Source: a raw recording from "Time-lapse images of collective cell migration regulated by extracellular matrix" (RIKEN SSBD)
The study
The authors seed human bronchial epithelial (NHBE) or MDCK cells sparsely or as stencil-shaped patches and film them to test how extracellular matrix affects collective migration. Conditions across the collection include a printed fibronectin zone or none, a Matrigel cover or none, and Matrigel locally carved with magnetic beads before imaging.

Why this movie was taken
It is the control for fibronectin patterning. Primary NHBE cells were seeded as a round patch through a PDMS stencil, since removed, that carried no fibronectin. No gel cover is described. The condition is inferred from the dataset name and the matching figure. The fixed bands at top and bottom are inferred to be marks under the dish tracing the stencil outline. Single-panel greyscale phase contrast, no fluorescent marker, 4x objective, 5.66 µm per pixel (field 3623 x 2718 µm). 400 frames, 5 min apart, 0 to 33 h 15 min; time 0 is the start of recording, at an unknown delay after seeding. No stimulus during the recording is documented. The last 8 of 408 recorded frames were cut because the image hazes and dims. One fixed contrast (gamma 0.8) is used throughout.

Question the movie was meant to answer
Without a printed fibronectin zone, how do the cells of the patch and its outline behave over time?

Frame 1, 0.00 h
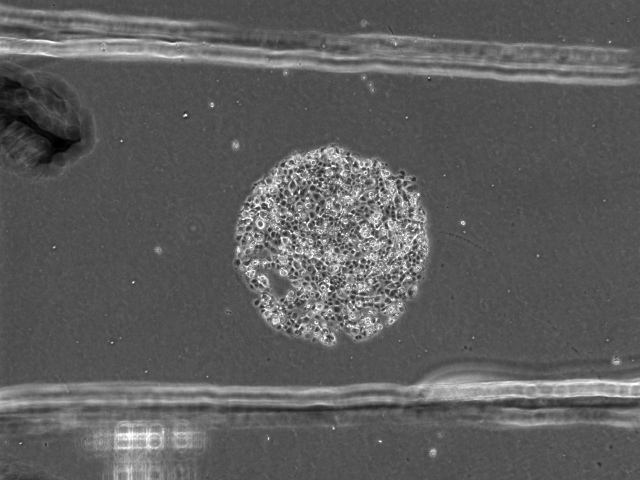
Primary human bronchial epithelial cells, the basal-like cells that can resurface a damaged airway, form this island about 1.1 mm across. In such epithelia generally, cadherin junctions couple neighbours mechanically, while integrins grip the matrix beneath. When a barrier is lifted, edge cells normally polarise toward the free space, extend Rac- and Arp2/3-driven lamellipodia and pull followers along, and both traction and release from crowding spread the sheet. That traction needs ligand. Without printed fibronectin, the cells must rely on proteins adsorbed from the medium or on matrix they secrete themselves, such as laminin-332 or cellular fibronectin. The movie therefore asks whether the island can spread, stays put, or retracts if cell–cell tension and contractility exceed adhesion.

At the start the island still keeps the stencil's round outline, with no broad lamellipodia or leader fingers resolved at this magnification. Most cells are tightly packed, small and polygonal, while many phase-bright, rounded ones are probably poorly spread, loosely attached on top, dividing or dying; one frame cannot separate these. The sheet is not fully confluent: a cell-free hole persists near one margin and a notch interrupts the rim nearby, probably from uneven seeding or cells lost with the stencil. The surrounding substrate is essentially empty, so any advance would face little competition from other cells.

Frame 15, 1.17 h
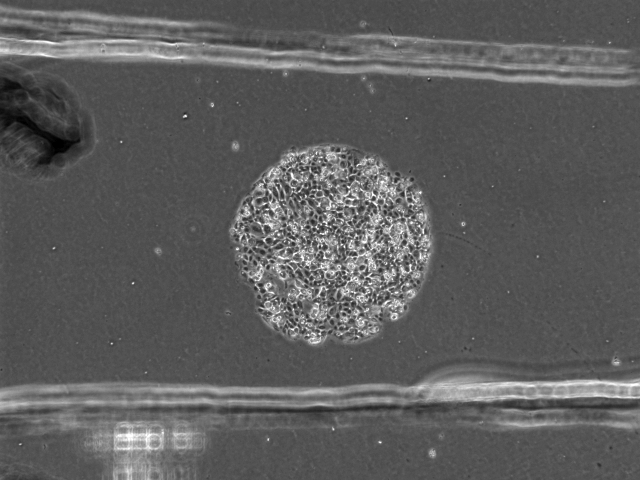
The island is repairing its gaps and edging outward, so the cells can adhere and pull without printed fibronectin. Cells bordering the internal hole spread into it over about an hour, leaving only a small, faint remnant, and the rim notch near it becomes much shallower. This is too fast for division to be the main source of cover; cells probably crawl in on lamellipodia, perhaps helped by a contractile actin cable, which this magnification cannot resolve. Repair is not uniform: further along the lower far rim, cells draw apart within the first half hour and leave a new, deeper notch.

The outer boundary advances much less, by only about 10–20 µm, under one cell width, mainly along the far and upper rims with a local bump on the hole side, and parts of the rim become smoother and flatter. Behind the hole side, cells lengthen and line up, suggesting that tension or coordinated movement is passing through their junctions. Fewer isolated phase-bright cells remain there, so some were probably still flattening or inserting into the sheet after seeding, though clusters persist elsewhere. This early expansion may therefore be spreading and decompression rather than sustained migration.

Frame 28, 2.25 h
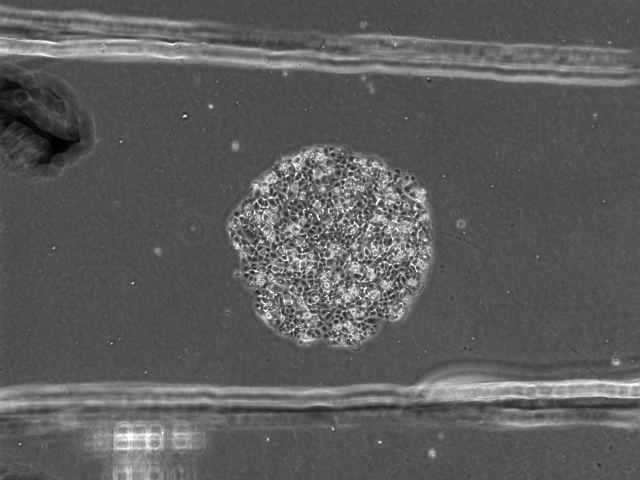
The sheet finishes sealing itself and its cells begin to stream together, although its outer boundary barely advances. Cells across the interior drift toward the lower edge and the former hole side at roughly 30 µm/h, most of them in similar directions, while the rim ahead gains only about 10–20 µm. The sheet is therefore coupled well enough to move collectively before its edge commits. Early uneven grip could have set this direction, but nothing here reports the cause.

The pale remnant of the internal hole shrinks steadily and is covered by about 1.9 h, and the small notch in the nearby lower rim flattens. Cells around a gap can pull on each other through their junctions as well as crawl, which may be why closure outpaces outward spreading where ligand is probably sparse. The deeper notch further along the rim persists.

Outward gains are local, up to about one cell width: a blunt corner on the hole side and a thin lip at the lower edge, perhaps a lamellipodium. No multicellular finger follows either.

The elongated, aligned cells behind the upper hole-side rim become shorter and more polygonal, so their shared elongation was transient even though movement is becoming more coordinated. Neighbour exchange or locally relaxing tension could explain this.

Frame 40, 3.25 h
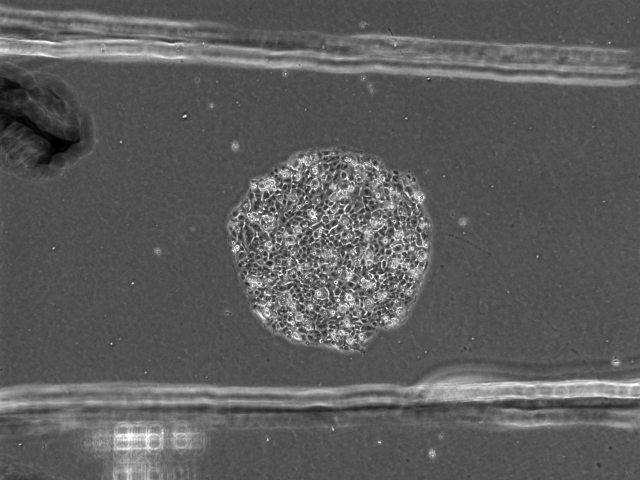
The island's cells now stream as one toward the lower edge and former hole side, at about 40 µm/h and in nearly the same direction, while the rim mostly reshapes and overall diameter hardly changes. Movement inside thus runs ahead of the margins: the lower edge and its hole-side flank gain only about 10–20 µm, and the upper rim draws in by a similar amount and becomes dented near its far shoulder. Cells being pulled away from an upper rim that has not yet let go should raise tension there.

Along the former hole side, rim cells turn the ragged stretch into a smooth, nearly straight margin, and the bump beside it merges into that margin. The deeper lower notch becomes shallower as its flanks spread, although a pointed lip beside it persists without recruiting a column of followers. Junctional and cortical tension, perhaps including actomyosin along the margin, probably keeps the rim smooth where traction is modest.

A phase-bright cluster bulges beyond the far rim from about 2.6 h, then draws partly back; its cells are probably weakly attached.

Cells in the upper centre look longer and more aligned again, which fits stretch between the moving interior and the lagging upper rim.

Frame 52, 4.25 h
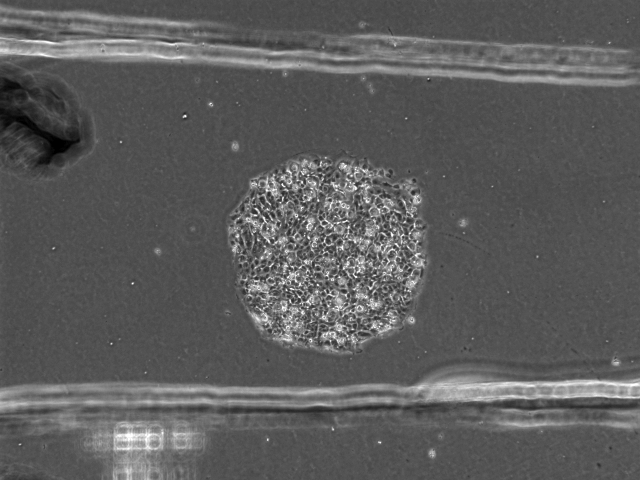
The whole island begins to move bodily, with the lower hole-side flank leading and the upper and far-side rims trailing. Cells stream toward that flank at nearly 50 µm/h. The upper rim draws in by about 50 µm and the far rim by about 30 µm, while the lower hole-side flank advances about 40 µm. Covered area falls only about 1%, so this is mainly displacement with slight contraction. The leading cells probably have better grip, or simply started earlier; junctions carry the pull back across the sheet.

Cells at the upper far shoulder, diagonally opposite the advancing flank, stay out as a corner while the rim on both sides recedes, as if better-adhered cells pin it while their neighbours yield. Just inside that corner, from about 3.75 h, cells stretch into an arc roughly parallel to the margin, with darker, thinner-looking sheet between them by 4.25 h. That suggests rising tension where the moving sheet pulls on its anchored trailing edge, probably through junctions and actomyosin; cell rearrangement could also contribute.

The lower notch, by contrast, is nearly filled and its pointed lip merges into a smoother margin, as cells keep arriving behind it. A rounded, phase-bright cell emerges beyond the lower far rim by 4.25 h, probably shed or loosely attached.

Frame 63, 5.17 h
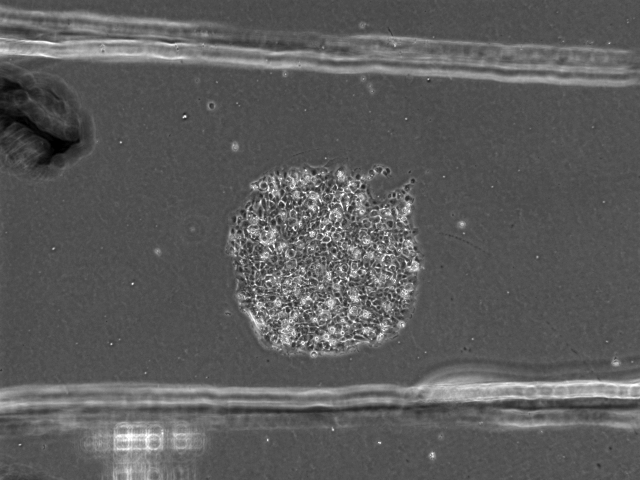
The moving island now tears at its stretched upper far shoulder: the sheet is drawn away from cells that do not let go, and tension exceeds what the junctions there can hold. The thin arc inside the corner opens into a slit by about 4.6 h. Its bridging strands then give way, leaving an open notch roughly 150–200 µm across by 5.17 h. Small, dark cells remain near the old margin as broken horns while the sheet behind them recedes. This supports the idea of pinned trailing-edge cells, with cell–cell connections failing before their grip on the substrate.

The upper and far rims each withdraw roughly 50 µm, one to two cell widths, while the lower hole-side flank advances about 25 µm. Cells near the upper rim travel about twice as fast as those near the lower edge, so the sheet compresses along its path as well as moving. Traction is probably uneven around the patch, though this movie does not measure it. Faint streaks outside the upper rim may be retraction fibres. Elongated cells on the hole side become more compact, consistent with this compression or with tension being released.

The rounded cell at the lower far rim moves inward with it, so it was probably tethered rather than shed.

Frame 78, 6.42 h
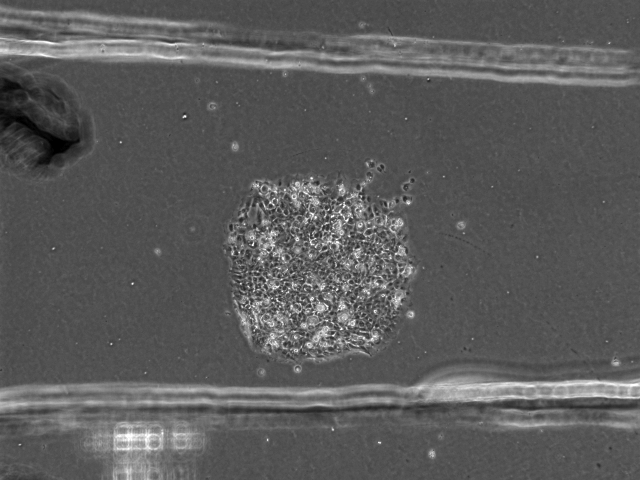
The island keeps travelling toward its lower hole side and shrinks a little as it goes. The upper rim draws in by roughly 60 µm and flattens between corners that hold, and the far rim recedes roughly 40–60 µm. Ahead, the lower hole-side corner gains about 50 µm and the lower edge about half that. The island's centre now lies some 150 µm from where it began, yet its area is only about a tenth below its peak. Cells still move in nearly the same direction, so the junctions left after the tear still couple the sheet.

At the torn shoulder, the notch's flanks withdraw and its horns break into separate small, dark cells near the old margin. These cells do not visibly spread or migrate away, so they still adhere but have probably lost junctions to the sheet; some may be dying.

From about 5.6 h, cells inside the upper hole-side corner stretch into a fan with darker, thinner sheet between them. This resembles the arc that preceded the first tear, but no open breach follows by 6.42 h. Cells also line up along the lower far rim, beside a pointed lip.

Rounded cells separate from the lower edge, and the far-rim cell I judged tethered now sits clear of the sheet, making loose attachment or shedding likelier.

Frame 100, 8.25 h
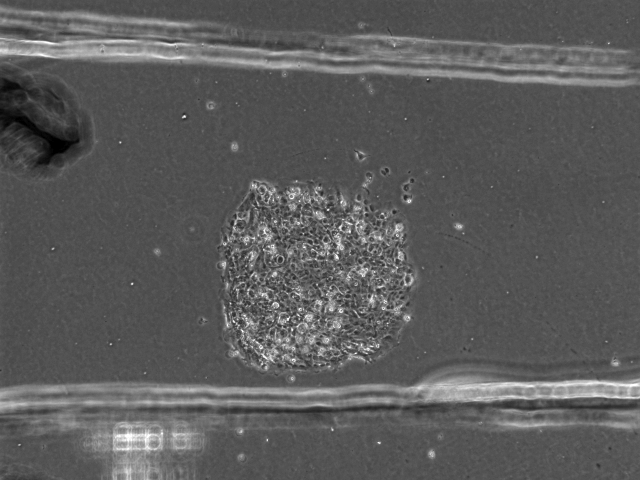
The island's collective drift stalls and gives way to lopsided spreading. Cells in the upper part slow almost to a stop by about 8 h, while those in the lower part keep moving outward, so the sheet switches from compressing along its path to stretching. The lower edge advances roughly 60 µm and the lower hole-side corner about 100 µm, squaring off that corner, while the far rim nearly holds and the upper rim gives another 30–60 µm over much of its length. Cells on the advancing sides probably now gain enough traction, perhaps on matrix they have deposited, to outpull the sheet's tension. Thin lips at the lower edge fit lamellipodia, and cells behind the lower far rim lengthen and align, but the front stays broad, without multicellular fingers.

The fan in the upper hole-side corner persists as stretched strands without tearing, so that corner still bears tension. Darker, less phase-bright cells across the centre suggest flattening.

One cell left outside the torn shoulder becomes angular and moves about 70 µm outward, so not all the stragglers are inert; its neighbours remain compact and nearly stationary.

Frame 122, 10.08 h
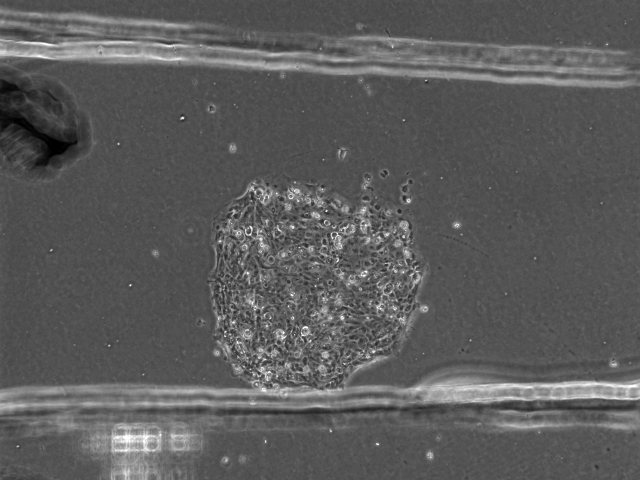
The island now spreads on three sides, so its recovery has become net expansion: it reaches roughly 1.2 mm across, beyond its starting width. The lower edge gains about 100 µm, and the hole-side and middle far rims each gain roughly 60 µm, while the upper rim barely moves. Most cells inside become darker and longer, with fewer bright rounded ones, and those in the lower far region align toward the advancing margin. Flattening therefore probably supplies much of the new area, with traction transmitted through junctions; deposited matrix could explain the improving grip.

Between the lower front and far rim, the edge lags as a smooth, concave arc with a thin lip. That shape fits a tensed margin strung between better-adhered flanks, perhaps by an actin cable. The hole-side fan elongates as its rim moves out, so its stretch now probably reflects outward pull as well as contraction.

The migrating cell beyond the torn shoulder turns, moving about 100 µm parallel to the upper rim, while most stragglers stay put.

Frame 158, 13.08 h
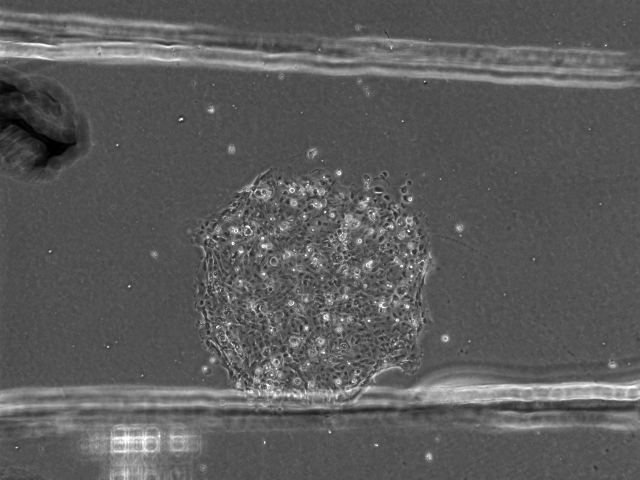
The island now expands on nearly every side, reaching roughly 1.3 mm across, so the upper rim no longer lags. The hole-side, far and upper rims each gain roughly 60–80 µm, and the lower edge moves in under the outline mark. Steady gains without a printed ligand fit cells improving their own grip, perhaps by laying down matrix; flattening probably still supplies much area, and division may add some.

At the torn shoulder, the sheet creeps back to the compact stragglers and largely fills the notch, showing that the tear did not leave lasting damage. The fan inside the hole-side corner fades into a more even sheet, probably as neighbours spread into the stretched area.

The lower far flank pushes out as a blunt lobe, while the concave arc beside it advances but curves more tightly, supporting a tensed margin held between adherent flanks. Elsewhere, cells lie along the rim, so tension probably still runs along it.

The lone migrant covers about 170 µm more alongside the upper rim, so this substrate supports single-cell crawling faster than the sheet's advance.

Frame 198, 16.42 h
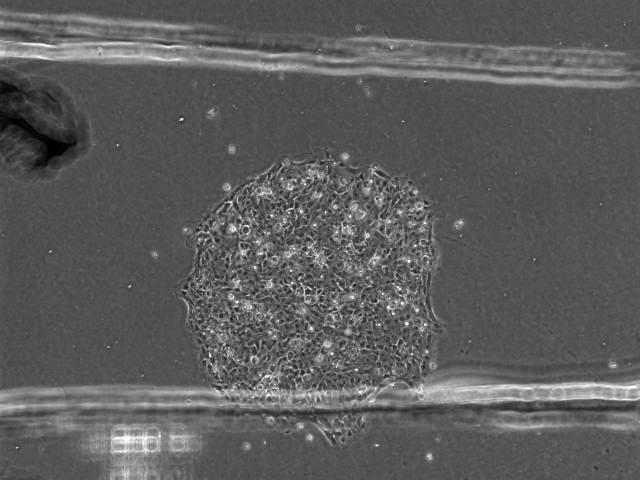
The sheet's expansion now becomes locally directed: a triangular, multicellular tongue pushes out from the lower edge while most other margins advance together. The tongue emerges past the outline mark by about 14.2 h and gains roughly 200–250 µm over the interval, with concave flanks and many cells behind its tip. Earlier fronts lacked such fingers, so a few better-gripping cells may now lead followers through intact junctions, though the mark obscures the tongue's base.

Smaller points form on the hole-side and far rims, with smooth concave edges between them. That scalloping fits tensed, perhaps actin-lined margins strung between strongly adherent cells, and the concave arc at the lower far flank persists as it moves outward.

The upper rim gains roughly 75 µm and up to 100 µm at its middle, and the sheet envelops the stragglers, some of which spread as it reaches them, erasing the torn shoulder. The lone migrant also meets this rim and is taken into the sheet by about 15.3 h. Inside, cell outlines become sharper and more open from about 15.3 h; cells are probably spreading and stretching, but looser junctions could look similar.

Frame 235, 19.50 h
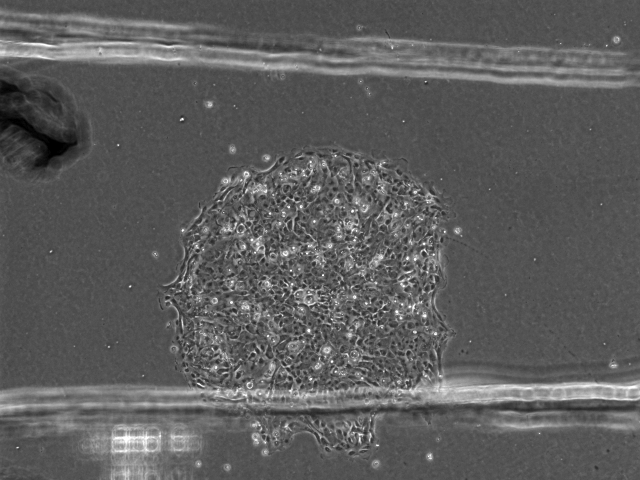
The island keeps spreading on most sides, reaching about 1.6 mm across its main body, but advance along the lower front now shifts from one narrow tongue to a broader edge. The tongue gains only about 40 µm at its tip, far less than before, and turns from a triangle into a blunt, square-ended column as cells fill in behind its leaders. Beside it a second, smaller lobe extends, leaving a smooth arch between them. That shape again fits a margin under tension between two better-gripping groups. Slowing could mean the leaders' traction is limited by pull from followers, or that leadership is being shared.

The old concave arc at the lower far flank shallows by about 18 h and is then lost at the outline mark, so it has probably filled or advanced there, though the mark hides which.

The hole-side rim gains roughly 80–100 µm, its point keeping elongated cells behind it, and the far rim somewhat less; the upper rim advances more slowly, by about 40 µm. Long cells also point toward the new lobe, suggesting that pull from the edge reaches followers.

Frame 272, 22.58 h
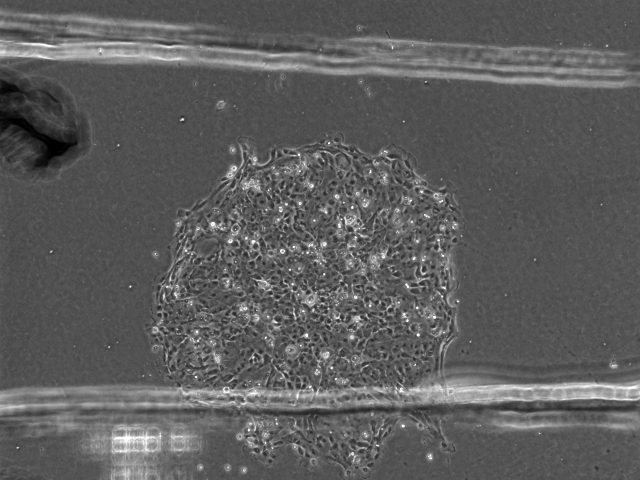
The island keeps expanding, and its edge both recruits new leaders and fills in behind old ones, bringing the main body to about 1.7 mm across. The lower tongue resumes, gaining roughly 100 µm and narrowing to a point again, so its earlier slowing was not a lasting limit. The neighbouring lobe gains less, but cells fill much of the arch between them.

On the tongue's other side, a thin strand only a few cells wide emerges past the mark from about 20 h and reaches about as far as the lobe. Such slender growth suggests strongly gripping leaders still joined to followers.

Along both lateral margins, concave stretches fill while their points gain less, leaving smoother rims with cells aligned along the edge. The upper rim, which still advances more slowly than the hole side, now pushes out local points with tensed arcs between them.

Inside, a smooth, pale patch appears near one margin by about 22 h, probably very flattened cells, though a small gap could look similar.

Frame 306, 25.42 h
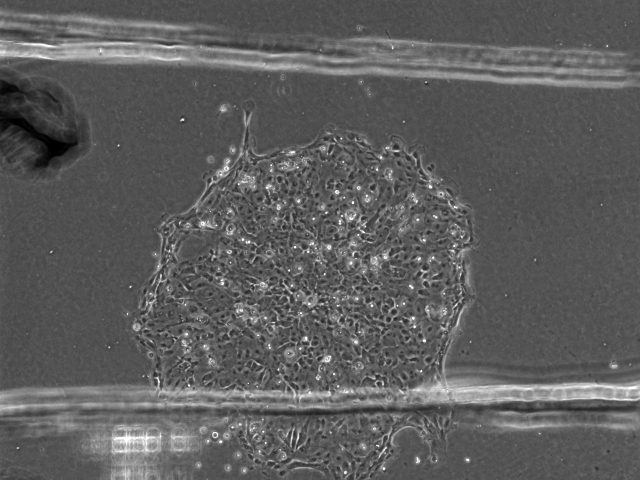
The island keeps widening, to about 1.9 mm, but outward pull now seems to exceed how fast cells can fill the stretched sheet behind its rim. The pale patch enlarges from roughly 120 to 200 µm across and gains a smooth, rounded border by about 24 h. Its interior shows no nuclei and is nearly as featureless as bare substrate, so a gap is now more likely than the very flattened cells I favoured, though an extremely thin cell is not excluded. Aligned rim cells still enclose it as a narrow band, unlike the first tear, which broke through the margin.

From the nearby upper rim, a few cells extend a thin strand that gains about 200 µm and ends in a broad tip, with taut, concave margins at its base. Strongly gripping leaders probably outrun their followers.

Below the mark, the tongue leaves the field while the lobe beside it broadens and the arch between them advances. The slender strand on its other side reaches furthest near 23.5 h, then draws back, leaving a small rounded body near its former tip. Its base gains cells, so its leaders probably lost grip while followers kept arriving.

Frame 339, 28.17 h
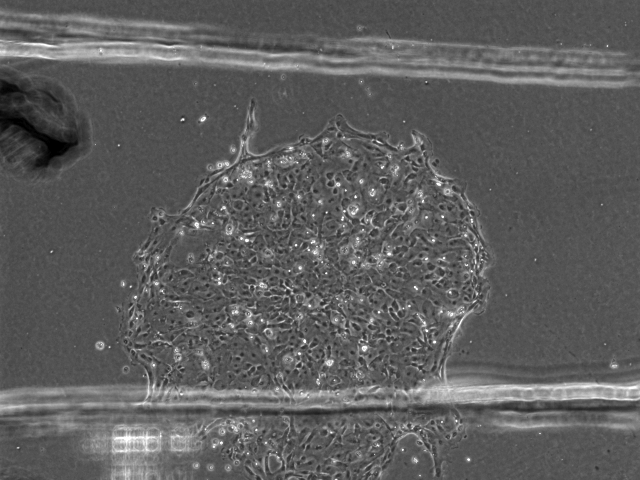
The island keeps widening, to about 2.1 mm, and cells now catch up with the gap they had left behind the rim. The band outside it moves out roughly 100 µm and thickens, while the gap's crisp border fades, so cells have probably spread thinly across part of it. Outward pull therefore no longer clearly outruns filling there. Below the mark, a smaller hole about 75 µm wide opens behind the broad front near 26.5 h, with a bright, rounded border that suggests tension.

The upper strand gains about 50 µm by 27 h, then draws back to near its starting length. Its broad tip narrows to a point while its base thickens, so leaders probably lose grip as followers arrive. Further along the upper rim, a broad, rounded lip, probably a lamellipodium, gives way to a sharp multicellular point between taut arcs.

On the opposite lateral margin, an indentation fills, but the concave edge below stays lined with parallel cells under probable tension. Also below the mark, the slender strand that had retracted regrows roughly 100 µm, so its loss of grip was reversible.

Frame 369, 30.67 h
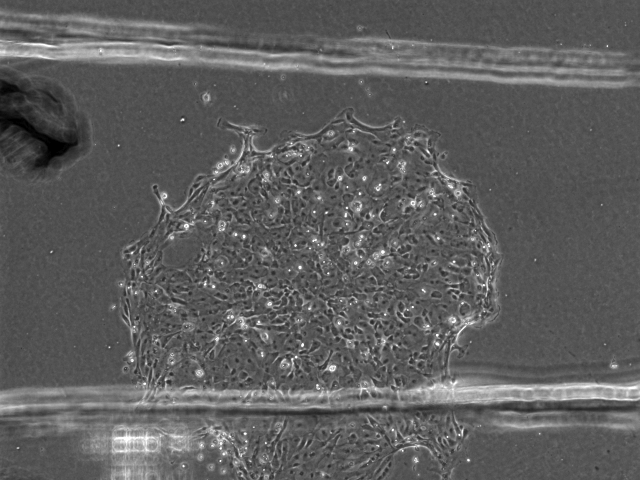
The island still widens, but only to about 2.15 mm, as its cells put more effort into remodelling local protrusions than into uniform advance. The upper strand shortens by roughly 150 µm, mostly by 29.4 h. Its end then spreads sideways into a T by 30.25 h, so the leaders probably lost forward grip but kept adhering and formed competing protrusions. Further down the same flank, a small point extends into a new strand about 130 µm long between concave margins.

The gap behind that flank regains a crisp, rounded border by about 29.4 h at roughly 150–200 µm across, so my inference that cells were filling it was wrong or the cover did not last; outward pull probably still keeps it open. The small hole below the mark, by contrast, is closed by about 29 h, so cells here can still seal gaps within a few hours.

On the opposite margin, the smooth concave arc becomes an angular nook as the corner above moves out and a small spur sprouts from the arc itself, so tension does not stop its cells protruding. Below the mark, followers thicken the regrown strand and advance the arch beside it, turning it into a broader front.

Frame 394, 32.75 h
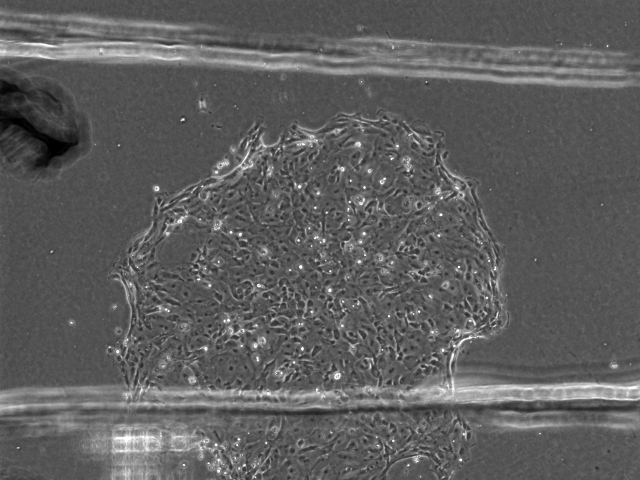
The sheet now trades most of its slender protrusions for a smoother, broader front, while widening slightly to about 2.2 mm. The upper strand's T loses one arm and then folds back by about 32.1 h, leaving small fragments near the old tip and a short point beside its thickened base. The newer strand further down that flank also withdraws by about 31.7 h, and the rim beside it straightens. Leaders probably lost grip as rim tension and arriving followers absorbed them. On the upper rim, cells fill the arcs between points, making a rounded margin, so follower filling, not only retraction, smooths the edge. Smoothing is not universal: lower on the first flank, cells draw into a new taut, concave arc beneath a small point from about 31.5 h.

On the opposite margin, the spur in the nook lengthens and a second protrusion rises from below toward it, nearly bridging a lens of bare substrate by 32.3 h. The pair then collapses onto the margin within about 15 min, and a taut, smooth edge returns, as if edge tension pulled the bridge in. The corner above gains about 50 µm. Below the mark, cells keep closing the arch. The gap behind the first flank persists, although its border blurs, so filling remains unproven.

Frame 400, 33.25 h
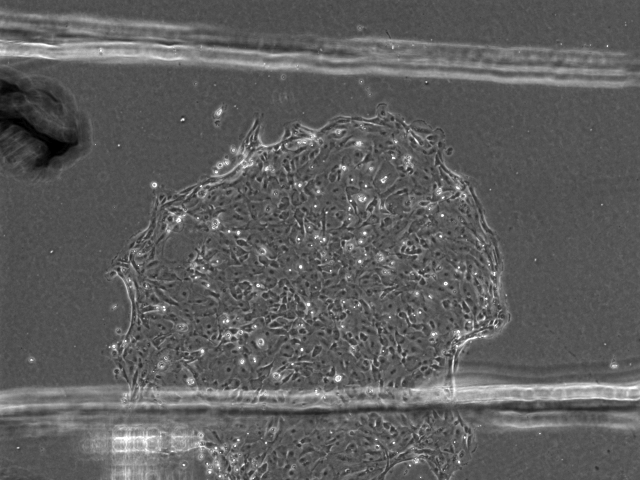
The island holds its width at about 2.2 mm over this last half hour, while a few rim cells keep probing, so the quiet outline hides active local protrusion. Small rounded lips, probably lamellipodia, swell at the crest of the upper rim and its far shoulder without drawing followers out. The short point left from the upper strand narrows to a single spike, its base still held between taut arcs, and the newer arc lower on that flank stays taut. On the opposite margin, the corner above the nook sharpens slightly, but the nook stays smooth and tense. The gap behind the first flank persists, still with a blurred border.

Over the whole movie, the island first shifts bodily and tears at its trailing side, then roughly doubles in width, so a printed fibronectin zone is not required for these cells to move together or spread. They probably build their own grip with deposited matrix, but without a label I cannot separate this from slow protein adsorption or continued cell flattening. The outline remains uneven, with leaders that advance, lose hold and are reabsorbed.

